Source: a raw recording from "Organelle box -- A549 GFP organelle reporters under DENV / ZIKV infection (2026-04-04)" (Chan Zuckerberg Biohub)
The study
Live A549 human lung adenocarcinoma cells, each well carrying one GFP-tagged organelle marker, were imaged in 3D on a spinning-disk confocal every 6 h, uninfected or with Dengue or Zika virus. For the GOLGA2 line each condition has two wells and 18 fields.

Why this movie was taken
It is one uninfected control field (well B4) from a collection made to follow organelles over time with and without infection; it was not chosen for what it shows. Left panel: GFP-tagged GOLGA2, a Golgi apparatus marker, in grey. Right panel: label-free phase of the same field, reconstructed from brightfield, one plane. There are 5 frames, at 0, 6, 12, 18 and 24 h after the first; filming began a few hours after virus was added to the infected wells. Scale 0.352 µm per pixel. GFP is a maximum projection that may not span the whole cell depth, shown with gamma 0.7 and fixed contrast; the brightest parts can saturate. There is no correction for bleaching, drift or focus. Cells can move, divide or detach unseen between frames. Predicted nucleus and membrane channels are not shown.

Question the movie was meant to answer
Without virus, what do the GOLGA2-labelled Golgi and the cells look like over 24 h, and does anything change, as a baseline for the infected wells?

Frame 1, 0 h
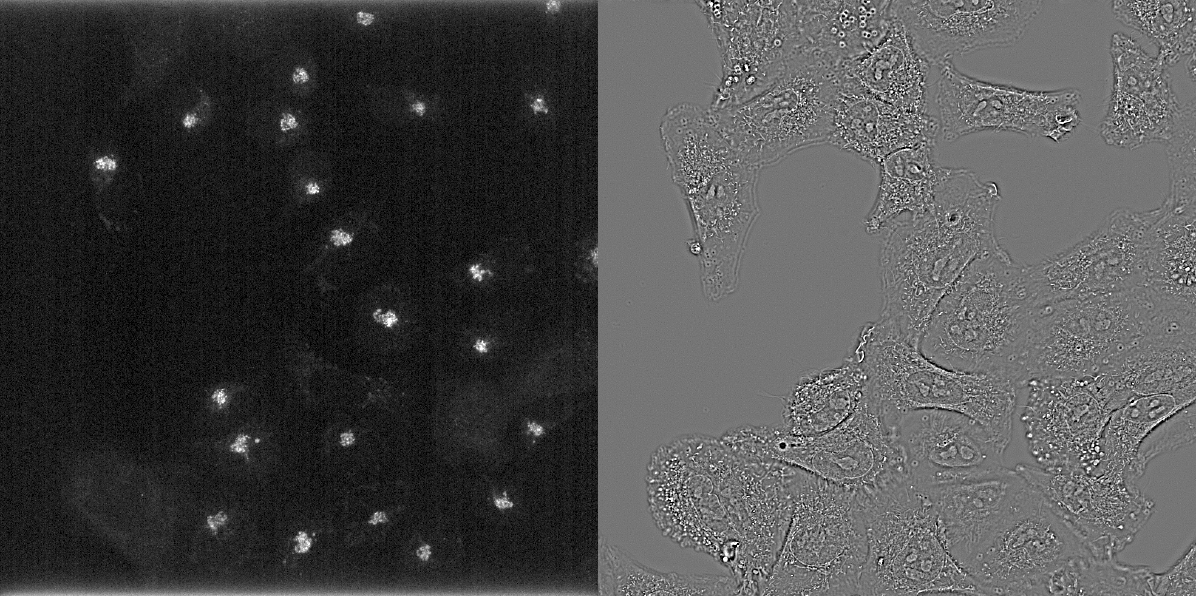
The GOLGA2 marker reports the Golgi of A549 lung carcinoma cells. GOLGA2 (GM130) is a matrix protein on the cytoplasmic face of the cis-Golgi, where cargo arrives from the ER. In other mammalian cells it helps tether incoming vesicles, while dynein gathers the stacks along microtubules near the centrosome and lateral links join them into a ribbon. That ribbon is dynamic: it normally breaks up in mitosis and is rebuilt in the daughters. Dengue and Zika virions mature through this same secretory route, so the infected wells may show remodelling. This uninfected field shows how much the Golgi varies without virus.

At the start, most cells hold their Golgi in a single compact cluster, several micrometres across, beside the nucleus. The close-up resolves lobes and gaps within the clusters, as expected of folded ribbon membranes, although the projection cannot prove continuity. The cells are flat and spread in a patchy sheet with open substrate to grow into, and none is clearly rounded for mitosis. They are not uniform: the large cell at the lower edge of the gap shows only diffuse haze, and a mid-field patch has faint scattered puncta. These probably reflect weak tagging, autofluorescence or a dispersed Golgi, which one frame cannot separate.

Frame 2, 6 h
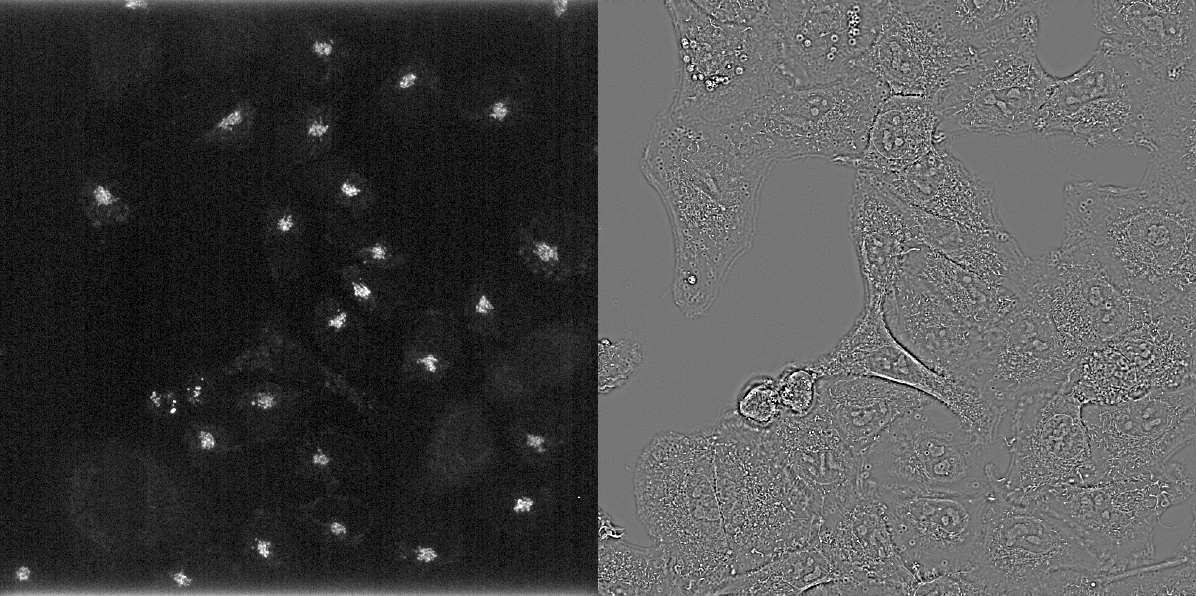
The clearest change is probably a division. Two small, rounded cells of matching size now sit side by side at the edge of the gap, and their GOLGA2 lies in several separate bright spots instead of one cluster. In other mammalian cells, GOLGA2 phosphorylated in mitosis binds importin-α, which displaces the vesicle tether p115 (PMC6754406), so the Golgi breaks up and can be shared out. After mitosis these pieces fuse and regather, so this pair is probably caught in late division or just afterwards. Its mother may be the compact cell with an intact Golgi seen there at 0 h: the pair's combined GOLGA2 signal roughly equals that cluster's, as sharing would predict. Dying cells could look similar; respreading would favour division.

Elsewhere the Golgi stays compact while cells move and reshape, narrowing both the large gap and the upper one. In the strip of cells between them, about three clusters have become five, all compact, so further divisions may have begun and ended unseen, although migration could also explain this. Haze without a cluster persists at the gap's lower edge, now across two adjoining flat cells, and the faint puncta lie in a stretched, flat cell with a visible nucleus, so mitotic dispersal is unlikely; weak tagging or autofluorescence remains possible.

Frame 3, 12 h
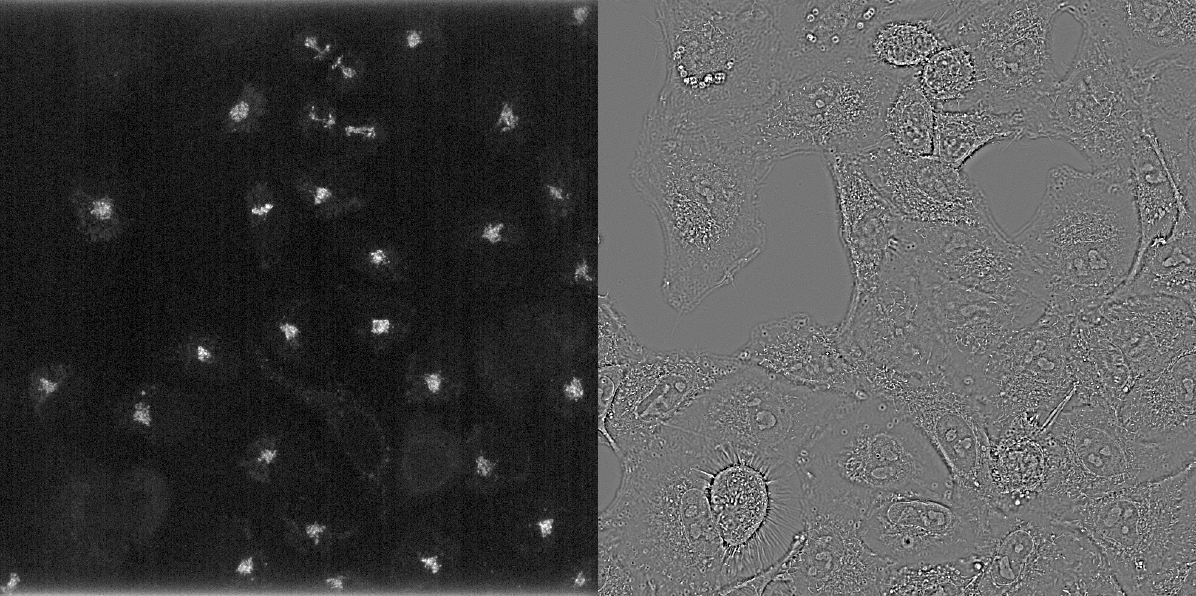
The cells keep dividing, and their Golgi is rebuilt within one 6 h interval. The rounded pair from 6 h is gone; flat cells with mostly compact GOLGA2 clusters now occupy that gap edge. This supports the division reading, with daughters respread and Golgi fragments regathered, though exact descendants cannot be traced.

Near the top, two regions that each held one Golgi cluster now contain two small, compact cells apiece, with GOLGA2 drawn into short chains. These are probably two new daughter pairs caught during Golgi reassembly. In other mammalian cells, scattered pieces fuse into ribbons before dynein draws them together beside the centrosome.

In the lower hazy region, one cell has rounded up on radial retraction fibres, adhesions left behind as its edge withdrew, which suggests mitosis. It shows only haze, as that region did before, so its lack of a cluster is not evidence of mitotic dispersal. Elsewhere the Golgi stays compact, and spreading cells narrow the gaps.

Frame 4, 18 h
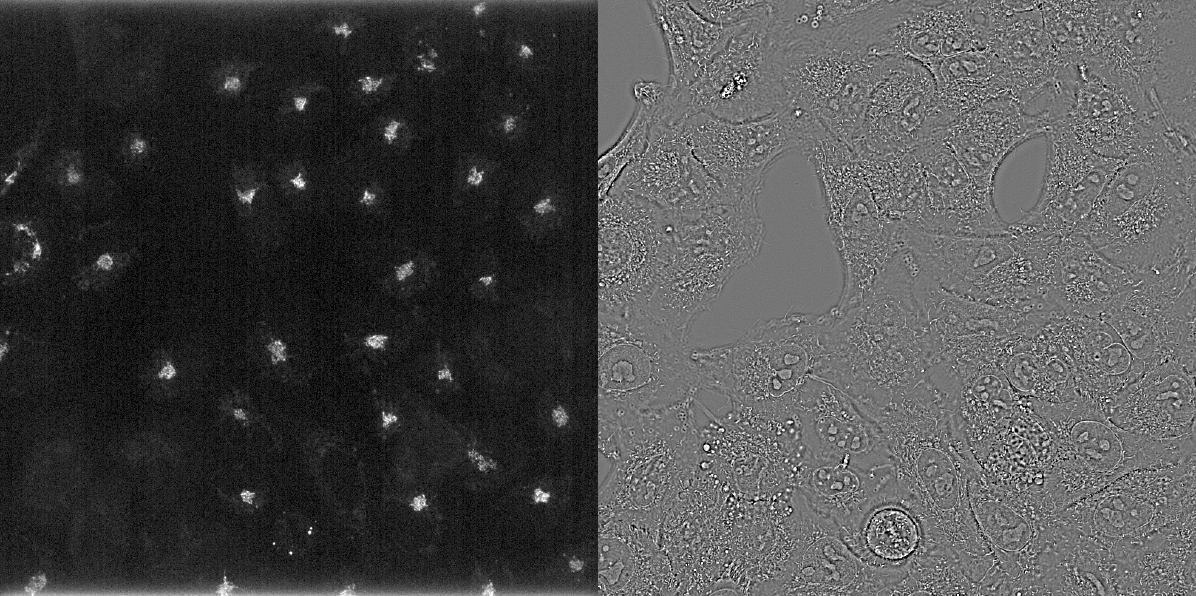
Cells keep cycling and moving in, and a compact Golgi remains the usual resting state. Around the two presumed daughter pairs near the top, four flat cells now hold compact GOLGA2 clusters instead of chains, supporting post-mitotic reassembly, though sisters cannot be matched. Beside them, a Golgi is newly broken into several pieces in a flat cell. A flat cell with one compact cluster lay there at 12 h, so this is probably an interphase Golgi that loosened; G2 unlinking of the ribbon, known in other cells (PMC10941482), or a different cell having moved in are alternatives.

On the left, the bare substrate is mostly covered by cells entering the field. One of them spreads its Golgi as an open arc almost 20 µm long around what looks like a nucleus. The single cell between this strip and the large gap is replaced by two flat neighbours with compact clusters, probably a division completed unseen.

A smooth, spherical cell low in the field is probably in mitosis: its GOLGA2 is only a few bright puncta over faint haze. A flat cell with a compact cluster lay at this spot at 12 h, so this is the best candidate so far for mitotic Golgi dispersal, although its identity is uncertain. The hazy rounded cell is gone; flat hazy cells, one ringed by droplets, occupy its area, so respreading is likely but loss cannot be excluded.

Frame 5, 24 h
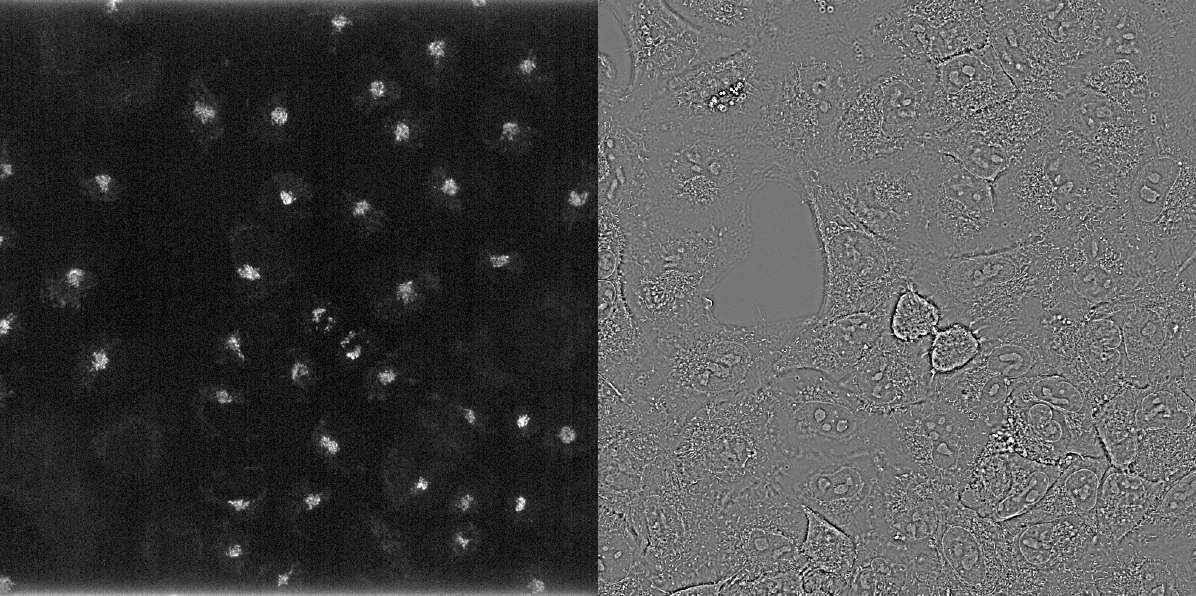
Cells are still dividing at 24 h, and the Golgi keeps returning to one compact cluster. Below the remaining gap, two compact, retracted cells of matching size sit side by side, probably new daughters. GOLGA2 forms several separate clumps in each, denser than the few puncta in the 18 h sphere, suggesting the mitotic pieces are already fusing and regathering.

That sphere is gone; flat or angular cells with compact clusters occupy its neighbourhood. This fits mitotic exit and Golgi reassembly, though its daughters cannot be identified. In the flat cell near the top, the scattered Golgi is replaced by one compact cluster, with no daughter pair beside it. A Golgi therefore probably loosened and regathered there without dividing, although cell exchange cannot be excluded. The open arc at the left edge is also absent, having either condensed or left the field.

Spreading, proliferation and cells moving in have closed the small gap and narrowed the larger one, while hazy cells persist, some with the haze drawn into a ring around the nucleus. The uninfected baseline is therefore a mostly compact interphase Golgi with fragmentation that is mainly, but not only, linked to probable divisions, and without progressive dispersal across the sheet. Scattered Golgi alone would not indicate infection, even in a flat cell.

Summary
GOLGA2 marks the cis-Golgi. In most of these A549 cells the Golgi sits as one compact cluster beside the nucleus, as expected when dynein gathers linked stacks near the centrosome. In other mammalian cells, GOLGA2 phosphorylated in mitosis binds importin-α, which displaces the tether p115 and helps break up the Golgi (PMC6754406); the pieces regather in the daughters.

This field fits that cycle. At 0 h most cells show compact clusters. At 6 h a rounded pair carries several separate spots, and by 12 h flat cells with mostly compact clusters occupy that edge. At 12 h two new presumed daughter pairs hold their Golgi as short chains, replaced by compact clusters by 18 h. At 18 h a smooth sphere contains only a few puncta, probably mitotic dispersal. At 24 h another pair holds coarse clumps, probably reassembling. Not every open Golgi is mitotic: at 18 h one flat cell has a scattered Golgi and another an arc almost 20 µm long. Meanwhile visible clusters rise from just over 20 to over 35, partly by cells entering at the left, and the spreading sheet narrows its gaps.

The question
Partly answered. Without virus, the typical GOLGA2 pattern stays a compact juxtanuclear cluster in all five frames: clearly broken-up Golgi stay below about 10% of those measured, with no progressive dispersal. What changes is cell number and crowding, plus local fragmentation, mostly in probable dividing cells (6, 12, 18 and 24 h) and sometimes in flat ones. Fragmentation no longer appears at those places in the following frame when there is one.

This field is at the compact end of the controls. By the same measure, two fields of the other uninfected well show about 10 to 30% broken-up Golgi, many extended around the nucleus of flat cells. One Zika field rises from about 15 to 40% over 24 h. Scattered Golgi in flat cells is therefore not specific to infection; a viral effect needs a rise above pooled controls, compared by well.

The movie cannot time fragmentation or match sisters at 6 h spacing, and a few fields cannot give the control rate. Without bleaching and focus correction, it also cannot support claims about GOLGA2 amount.

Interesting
1. Some cells lack a GOLGA2 cluster throughout. The cell packed with large droplets near the top shows none at its position from 6 to 24 h, and large granular cells low in the field show only haze, sometimes ringing the nucleus. Similar hazy cells lie in groups in other control fields, mostly without obvious droplets, so inherited poor tagging is the simpler guess. The absence is fairly certain, the link to droplets weak. Antibody staining for GOLGA2 and another Golgi protein, with a lipid dye, would separate these.

2. Post-mitotic Golgi takes several forms: spots (6 h), chains (12 h), clumps (24 h). These may be successive reassembly stages, which is plausible but unordered here. Imaging every few minutes with a chromatin marker, with and without nocodazole, would test the order and its dependence on microtubules.

3. One flat cell near the top appears to go from compact (12 h) to scattered (18 h) and back (24 h) with no daughters beside it. It may be a reversible interphase loosening, or an exchange of cells between frames. Confidence is low; continuous tracking with a cell-cycle reporter would tell.

4. Two neighbouring presumed daughter pairs appear together at 12 h. Their mothers may have been sisters with inherited cycle timing, or this is chance. Confidence is low; lineage tracking across many fields would tell.

